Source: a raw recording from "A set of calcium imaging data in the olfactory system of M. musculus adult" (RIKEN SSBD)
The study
The authors use in vivo two-photon GCaMP imaging at several levels of the adult mouse olfactory system, from sensory neurons to mitral/tufted cells, to compare activity during nasal airflow and during odors.

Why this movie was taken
It is trial 2 at airflow rate 300 (probably mL/min) in field "posterior3", one of repeated trials at rates including 50, 100, 200 and 300. It films olfactory sensory neuron axon terminals in olfactory bulb glomeruli; the GCaMP variant is not recorded. Both panels show the same 509 x 509 µm field (1.99 µm per pixel). Left, gray: fluorescence, lightly smoothed. Right: dF/F against the mean of 0-9 s, blurred by 4 µm; black no change, red +12%, yellow +32%, white +60% or more, blue -10%, cyan -20%. There are 104 frames, 0.429 s apart, each a 3-frame running mean, from 0.0 to 44.2 s of a 45 s recording. Airflow times were not recorded; onset near 13 s is only inferred from sampled trials, and the end is unknown. Motion, bleaching and detector offset are uncorrected. Single sniffs cannot be resolved; fast flicker or banding may be aliasing.

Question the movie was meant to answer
Does nasal airflow at this rate change calcium in sensory neuron terminals, and if so in which glomeruli, when and in which direction?

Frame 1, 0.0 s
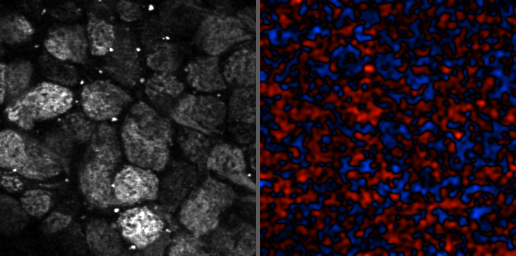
Olfactory sensory neurons are resting at baseline here, their axon terminals packed into some thirty to forty glomeruli on the bulb surface. Each glomerulus is known from other work to collect axons from neurons expressing one odorant receptor type, so each rounded, finely mottled territory is probably one receptor channel. The dim seams between them are where juxtaglomerular cell bodies normally sit, unlabelled here. When spikes reach these terminals, calcium enters, GCaMP brightens, and glutamate is released onto mitral, tufted and periglomerular cells. GABA from local interneurons, and dopamine, which in the bulb comes from short axon cells, can in turn inhibit the terminals (PMC7304284).

The experiment asks whether air moving through the nose changes terminal calcium without an added odor. Many sensory neurons are known to respond to mechanical pressure through the same cAMP pathway used for odors, so airflow could drive some glomeruli and spare others; a fall in calcium would suggest less ongoing input or presynaptic inhibition.

At present no glomerulus stands out: dF/F is a patchwork of small rises and falls, finer than the glomeruli and ignoring their borders, as expected from noise within the reference period. A few glomeruli are much brighter at rest, but this could reflect GCaMP expression, axon density or focal depth as easily as higher resting calcium.

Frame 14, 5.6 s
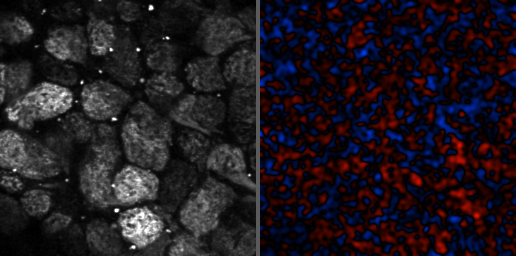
The sensory neuron terminals stay at rest over these 5.6 s: no glomerulus shows a rise or fall that fills its territory and lasts. The small dF/F patches reshuffle between moments and cross glomerular borders. A faint, widespread dip near 2.6 s is gone by 3.9 s, and because it spans many receptor channels without following any of them, it is more likely noise or slight tissue movement than a calcium change.

Quiet here does not mean silent. Olfactory sensory neurons are known to fire spontaneously, but each glomerulus pools thousands of axons, so unsynchronized spikes would probably average into a steady calcium level. Breathing-locked input could also be missed at this sampling rate.

The brightest glomeruli keep their rank throughout, so their brightness is a stable property rather than a passing burst, though expression and tonic calcium still cannot be separated. This steadiness gives a usable reference for any later airflow response.

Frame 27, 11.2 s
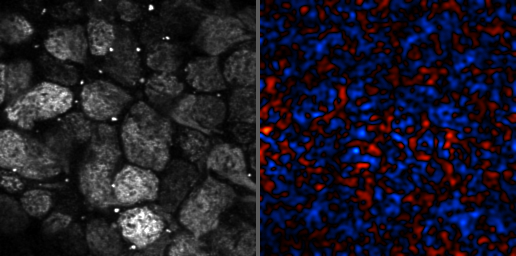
The sensory neuron terminals are still at rest at 11.2 s, with no glomerulus showing a sustained calcium change. The closest candidate is a weak rise at 9.4 s over two neighbouring glomeruli near one edge of the view. It crosses the seam between them and has mostly faded by 10.3 s, so it is not convincing as activity in one receptor channel.

By 11.2 s the field leans toward lower dF/F by less than 1%, with small rises and falls side by side inside single glomeruli. Terminals sharing a receptor would be expected to change together, so noise or a slight focus change is the likelier cause; the tissue as a whole has not shifted sideways. A small, shared drop in spontaneous input cannot be excluded, but one moment is too little to claim it.

Comparisons after 9 s fall outside the reference period, so this continued quiet is a fairer test of the baseline. If airflow does begin near 13 s, the terminals enter it without an ongoing response.

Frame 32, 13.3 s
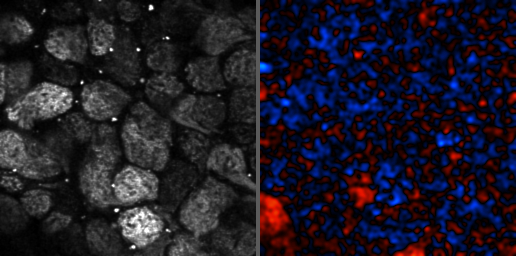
The first glomerulus-shaped calcium rises appear at 13.3 s. The terminals in a glomerulus that is dim at rest, in the corner beyond the small mottled glomeruli, brighten together by about 10%, with no such rise at 12.9 s. A second glomerulus, cut by the field edge next to the lower of two bright ones, rises by about 7%. Because each rise fills a compact territory and leaves its neighbours flat, it probably reflects synchronized input from one receptor population rather than tissue movement. A dim glomerulus among the first responders also shows that resting brightness does not predict responsiveness.

A faint patch in the end of the elongated glomerulus beside a bright one has hardly changed since about 12 s and barely exceeds baseline noise, so it is not yet a response.

The timing fits the inferred airflow onset near 13 s, though the running mean can make a rise appear almost half a second early. Most glomeruli do not respond. Dips of 2-3% over the two bright glomeruli are matched by dips over several others, so a small shared drift is likelier than suppression.

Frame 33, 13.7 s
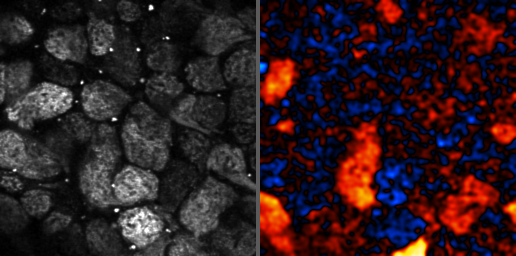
Sensory neuron input now recruits several glomeruli almost together. Within 0.43 s, calcium rises by about 15% through the whole elongated glomerulus and a dim one at the field edge beside a bright elongated neighbour, and by 8% in a large one near the opposite corner; small glomeruli at other edges join too. The corner responder strengthens to about 17%. The edge glomerulus next to the lower bright one is now the strongest, about 35% on average and approaching 50% in its brightest part, so its onset was real.

The rises stop at glomerular borders while the anatomy stays in place, arguing for synchronized receptor-specific input over movement. This fits airflow starting near 13 s, but mechanical drive cannot be separated from trace odors in the air.

Most glomeruli remain near baseline. The two bright ones are 3-4% low, now in a more territory-shaped pattern but hardly deeper than the shared dip before the surge, so suppression cannot yet be claimed.

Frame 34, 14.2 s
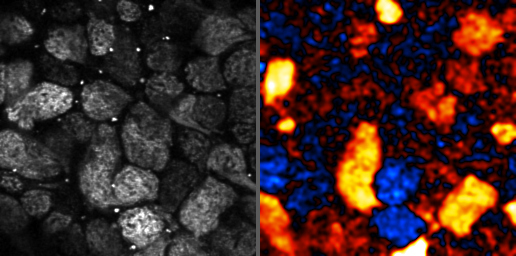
Sensory neuron input is now pushing the terminals in two directions. In the glomeruli already recruited, calcium climbs steeply: within 0.43 s the elongated glomerulus doubles from 14% to 28%, the large one toward the opposite corner goes from 8% to 27%, and the edge glomerulus next to the lower bright one reaches 60%. A small round glomerulus at another edge jumps from 10% to 40%. The early corner responder gains little, so receptor channels differ in pace. Weaker rises join in several other glomeruli, including a large, fairly dim one, probably as less sensitive channels are recruited.

The two bright glomeruli now fall together by 6-8%, filling their territories right up to the rising elongated neighbour, and a small mottled glomerulus at the field edge falls as much. With no visible shift in anatomy, this is probably a real calcium decrease. A fall requires ongoing calcium to remove, so these terminals were probably tonically active at rest. The fall clears the small pre-onset drift only now, with the excitation or up to about half a second behind it. Presynaptic GABA or dopamine could act that fast, but so could a direct drop in sensory neuron firing.

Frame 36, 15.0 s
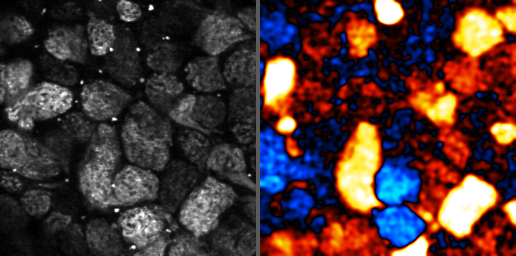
The sensory neuron terminals are pulling further apart, while one responder has already switched off. The corner glomerulus that was among the first to respond falls from about 20% at 14.2 s to baseline by 15.0 s. Its calcium entry must have dropped sharply; rapid adaptation, brief drive or delayed presynaptic inhibition could each explain this.

Elsewhere input is still building. The large glomerulus beyond the two suppressed ones passes 60%, the large, fairly dim one in another corner climbs to about 45%, and the small round edge glomerulus more than doubles its resting signal, the strongest response in view. The elongated glomerulus gains mostly before 14.6 s and then slows near 44%, perhaps as calcium entry and clearance approach balance.

The two bright glomeruli deepen to 12-16%. A large glomerulus at the field edge now joins them at 10%, and the small mottled one beside it is already 14% low. Steady anatomy and opposite changes across shared borders strengthen the case for suppression. Inhibition spreading from excited neighbours is possible, but GABA-B inhibition of these terminals is reported to act largely within a glomerulus (PMC7335155), so reduced sensory neuron firing is at least as likely.

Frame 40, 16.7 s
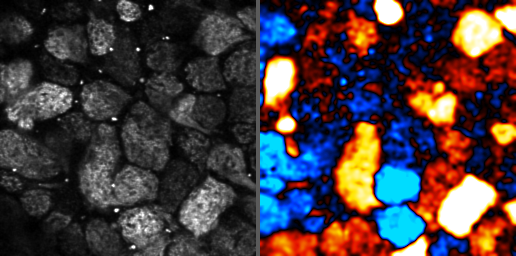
The sensory neuron terminals are moving from recruitment into a sustained, opposed pattern, with suppression still growing. The two bright glomeruli fall to 21-24% below baseline, past the point where the color scale bottoms out, and the large one at the field edge reaches about 18%. A glomerulus in another corner sinks to 14% below. This slow deepening fits calcium and GCaMP signal decaying after tonic input is reduced.

The early corner responder now drops below baseline, by about 15%. Simply ending its excitation would only return it to rest, so its spontaneous input is probably reduced as well, by adaptation in the sensory neurons or by presynaptic inhibition.

Excited channels divide. The elongated glomerulus slips from 44% to 35% and the edge glomerulus next to the bright pair from 90% to below 70%, suggesting partial adaptation, while the large responder beyond the suppressed pair climbs from 64% to 80% and the large dim corner one from 45% to 52%. Such differences argue against bleaching as the main cause. Faint dips of about 5% in central glomeruli could be weak suppression or bleaching.

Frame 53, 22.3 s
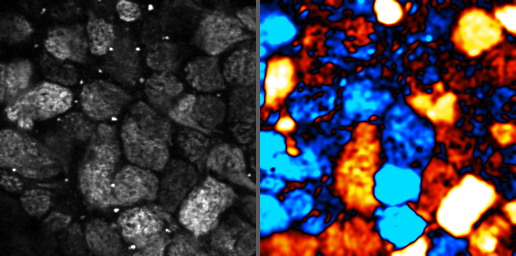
Suppression of sensory neuron terminals is now spreading to more receptor channels while much of the excitation fades. A central glomerulus near the tip of the elongated responder sinks from about 5% to 16% below baseline, and the large one beside it to about 9%. The early corner responder reaches 20%, and a glomerulus in another corner nearly 27%. Beyond the color scale's floor the bright pair keeps sinking, to 26-33% below rest, so suppression there had not finished either. The central dips I left open earlier now fill whole glomeruli, favouring a real calcium decrease, though bleaching may add to it.

This deepening lasts over five seconds, longer than GCaMP decay alone would usually take, so tonic input is probably still declining through slow sensory neuron adaptation or building presynaptic inhibition.

The elongated glomerulus slides from 35% to 24%, the large dim corner one from 52% to 41%, and the dim edge one from nearly 80% to just over 50%. None falls abruptly, suggesting adaptation under continued drive rather than airflow ending. The large responder beyond the suppressed pair holds at 80%, and one weak responder near it still climbs, so channels differ in adaptation and uniform bleaching cannot explain the falls.

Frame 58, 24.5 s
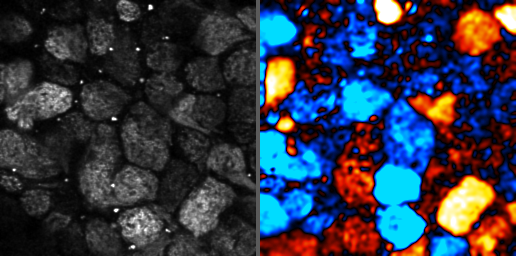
The sensory neuron terminals are now losing excitation together, probably because airflow has just ended or weakened sharply. Excited glomeruli decline only modestly until about 23.6 s, then drop within a second. The elongated one ends near 9%, the large dim corner responder halves from about 40% to 20%, the large one beyond the suppressed pair falls from 80% to 44%, and the edge glomerulus next to the bright pair from 60% to 16%. The small round edge glomerulus, the strongest responder, falls too but is still above 80%. Such a shared, accelerating fall across receptor channels differs from the earlier channel-specific adaptation. Calcium clearance and GCaMP decay would both trail the loss of input.

Most suppression does not lift yet. The upper bright glomerulus stays more than 30% low and the lower one recovers only a couple of percent. The central one near the elongated responder's tip deepens to about 22%, and a small mottled glomerulus that was weakly raised drops to 12% below baseline, as if losing the airflow drive exposed reduced tonic input underneath. A different small mottled glomerulus at the field edge is already recovering, from 17% to 11% below. Slow GABA-B signalling or slow recovery of sensory neuron firing could hold the others down. A field-wide dimming cannot explain changes of both signs.

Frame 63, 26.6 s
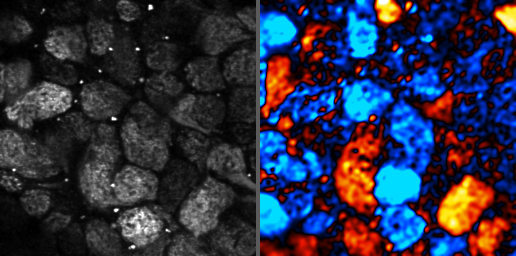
The sensory neuron terminals are now returning toward rest, and suppression lifts across most of the strongly suppressed channels. The large dim corner responder decays from 20% to near baseline by about 25.7 s. The small round edge glomerulus falls from above 80% to about 30%, while a corner glomerulus at the field edge still holds near 40% and the large responder beyond the suppressed pair slows near 24%. Slower calcium clearance or residual input could explain these tails.

The lower bright glomerulus and the large suppressed one at the field edge both recover from about 24% to 13% below baseline. The upper bright one rises as well, from 32% to 25%, although the color scale still shows it at its floor. Their calcium rises while excited channels still fall, so tonic input is probably resuming. The central glomerulus near the elongated tip turns at about 25 s, but a small mottled one sinks to 19-20% and has barely turned, and the early corner responder stays low, so recovery rates are channel-specific rather than a field-wide brightness shift.

The elongated glomerulus reverses too, from a low of about 7% near 24.9 s to 16%. Renewed firing or relief from presynaptic inhibition could cause this modest rebound. Together these changes support airflow having ended, though unrecorded timing leaves this inferred.

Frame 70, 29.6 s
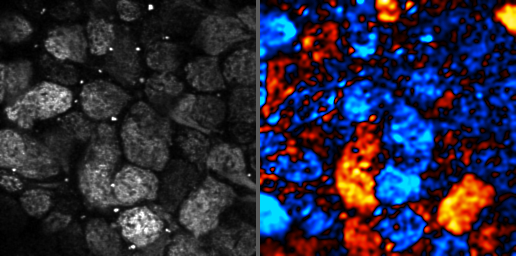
The sensory neuron terminals keep relaxing toward rest, and release from suppression advances in most channels at different rates. The upper bright glomerulus continues a steady climb, from 25% to 15% below baseline. The central one near the elongated responder's tip recovers from 19% to 12%, a small mottled one from 19% to 7%, and the suppressed glomerulus in another corner from 24% to 16%. Tonic input is probably resuming here, from recovering sensory neuron firing or fading presynaptic inhibition.

Meanwhile the strongest remaining responders decay slowly, one at a field corner from 40% to 34% and the small round edge one from about 30% to 18%, so excitation and suppression are both shrinking. The elongated glomerulus is the exception: its rebound continues from 16% to nearly 20%, mostly by 28.3 s, so it was not a brief fluctuation. It rises alongside its suppressed neighbour, which would fit shared relief from inhibition, though independent rebound firing is possible.

Recovery remains uneven: the early corner responder stays near 19% low, and the large central glomerulus stays 7-9% low with no net recovery. Opposite trends argue against a field-wide brightness change.

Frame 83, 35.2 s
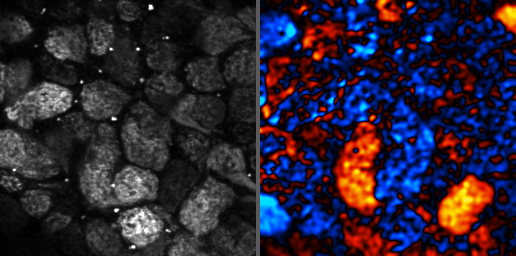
Suppression of the sensory neuron terminals keeps lifting, while excitation in a few channels has nearly stopped decaying. The upper bright glomerulus recovers from about 15% to 7% below baseline, mostly by 32.6 s, then slows. The central glomeruli recover to 5-7% below, the lower bright one and the field-edge one come close to rest, and the early corner responder finally turns, from 19% to 14% low. Tonic input is therefore probably returning across these channels, and this upward recovery argues against bleaching as the main cause of their dips.

The elongated glomerulus, by contrast, levels off at about 20% and ends slightly lower, the large responder beyond the suppressed pair holds near 20%, and the responder at a field corner still decays, from 34% to 27%. These levels, roughly ten seconds after the shared drop, last too long for GCaMP decay alone, so firing probably persists there, by after-discharge or residual stimulation. Sideways movement does not account for them, but a slow change in focal depth could contribute. Because the elongated glomerulus stalls while its suppressed neighbour still recovers, the shared-relief explanation I offered earlier is weakened.

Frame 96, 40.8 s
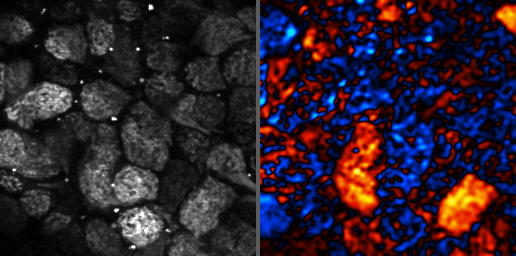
Sensory neuron input keeps normalizing in the suppressed channels, while a few excited channels remain modestly raised. The early corner responder recovers from 14% to 7% below baseline, and the upper bright glomerulus comes within about 3% of rest. The large central glomerulus lags, still roughly 5% low. Recovery now takes over ten seconds, slower than GCaMP kinetics, so it probably reflects slow return of spontaneous firing or fading presynaptic inhibition.

The elongated glomerulus and the large responder beyond the suppressed pair sag by about 3% around 38-39 s and then regain some or all of it, ending near 16% and 20%. The upper bright, field-edge and large central glomeruli dip by about as much at the same time. A sag shared by excited and recovering channels is likelier a slight focal change than a fluctuation in one kind of input. Decay of the raised channels is slow, only a couple of percent in over five seconds, which favours persistent firing over lingering calcium, although focal drift remains possible. A weak rise in a small glomerulus beside the central one fades to baseline, so not every excited channel persists.

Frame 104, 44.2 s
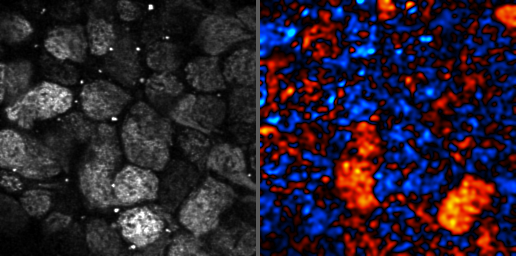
The sensory neuron terminals end the recording close to rest, with both excitation and suppression still unwinding. The early corner responder recovers from 7% to about 4% below baseline, so most of its tonic input has probably returned. The upper bright glomerulus and the large central one remain roughly 4% low, and the suppressed glomerulus in another corner lags at 6-7%.

The persistent responders slip together: the elongated glomerulus from 16% to 13%, the large one beyond the suppressed pair from 20% to 17%, and one at a field corner from 23% to 16%. Their slow decline probably reflects waning firing or residual stimulation; focal drift cannot be excluded.

Overall, this trial shows onset at about 13.5 s, glomerulus-specific rises and falls, and recovery outlasting 15 s. That fits an airflow response, but without recorded timing or an air-free control, it cannot separate airflow from trace odors.

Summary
Olfactory sensory neurons send axons into glomeruli, each known from other work to collect one receptor type, where terminal calcium controls glutamate release. Terminals stayed at baseline until about 13 s. A dim corner glomerulus and one at the field edge rose first, at 13.3 s. Many others followed by 13.7-14.2 s; by 15 s several had risen 60-90% and one had more than doubled. Two glomeruli that were bright at rest fell together from about 14 s to 21-24% below baseline by 16.7 s and 26-33% by 22.3 s, beside strongly excited neighbours, so these terminals were probably tonically active. Suppression spread to central glomeruli by 22.3 s while much of the excitation adapted. After about 23.6 s the excited glomeruli dropped together, probably because airflow ended or weakened. Suppression lifted from about 24-25 s at different rates. By 44.2 s most channels were near rest, but the elongated glomerulus, the large one beyond the suppressed pair and one at a field corner remained 13-17% high.

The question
Largely yes for a response, only partly for its cause. Terminal calcium clearly changes, in both directions and by glomerulus. At 13.7 s selected glomeruli rise while most stay near baseline. At 16.7 s about ten are strongly raised and several, including the bright pair, are suppressed. Sharp borders, opposite changes in neighbours and steady anatomy argue against movement, and later recovery argues against bleaching as the main cause. The frames at 29.6 and 44.2 s show slow, uneven return. One movie shows neither repeatability nor dependence on flow, but companion trials in this field help: three others at rate 300 repeat the timing and the main rises and falls, and single trials at 100 and 50 excite most glomeruli less (the large responder peaks near 85% here, 23% and 11% there). Airflow timing was not recorded and no air-free trial was seen, so trace odors carried by the air are not excluded.

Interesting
1. An early corner responder reversed sign: raised at 13.3-14.2 s, at baseline by 15.0 s, 15% below it by 16.7 s and nearly recovered only at 44 s. All four trials at rate 300 end up below baseline, to varying depth, but single trials at 100 and 50 stayed raised, so stronger flow may turn this channel off. Fast adaptation followed by lost spontaneous firing, or delayed presynaptic inhibition, could do this. The reversal is clear, the mechanism is not. GABA-B and D2 receptor blockers, with randomized flow rates, would test it.

2. Suppression need not come from excited neighbours. In the trial at rate 50 the upper bright glomerulus still fell 30%, though its elongated neighbour was only weakly raised after the first few seconds. GABA-B inhibition of these terminals is also reported to be largely intraglomerular (PMC7335155). I therefore favour reduced sensory neuron firing, with moderate confidence; recording sensory neuron somata in the epithelium would show whether firing itself falls.

3. The elongated glomerulus rebounded after about 25 s and stayed raised to the end. The rebound recurs in all four trials at rate 300 but is barely present at 100 or 50, so it is tied to the strong stimulus. After-discharge or residual stimulation is possible; confidence is moderate, because tissue shifts slightly in these trials too. Longer recordings with a calcium-insensitive reference label, volumetric imaging and filtered air would test it.

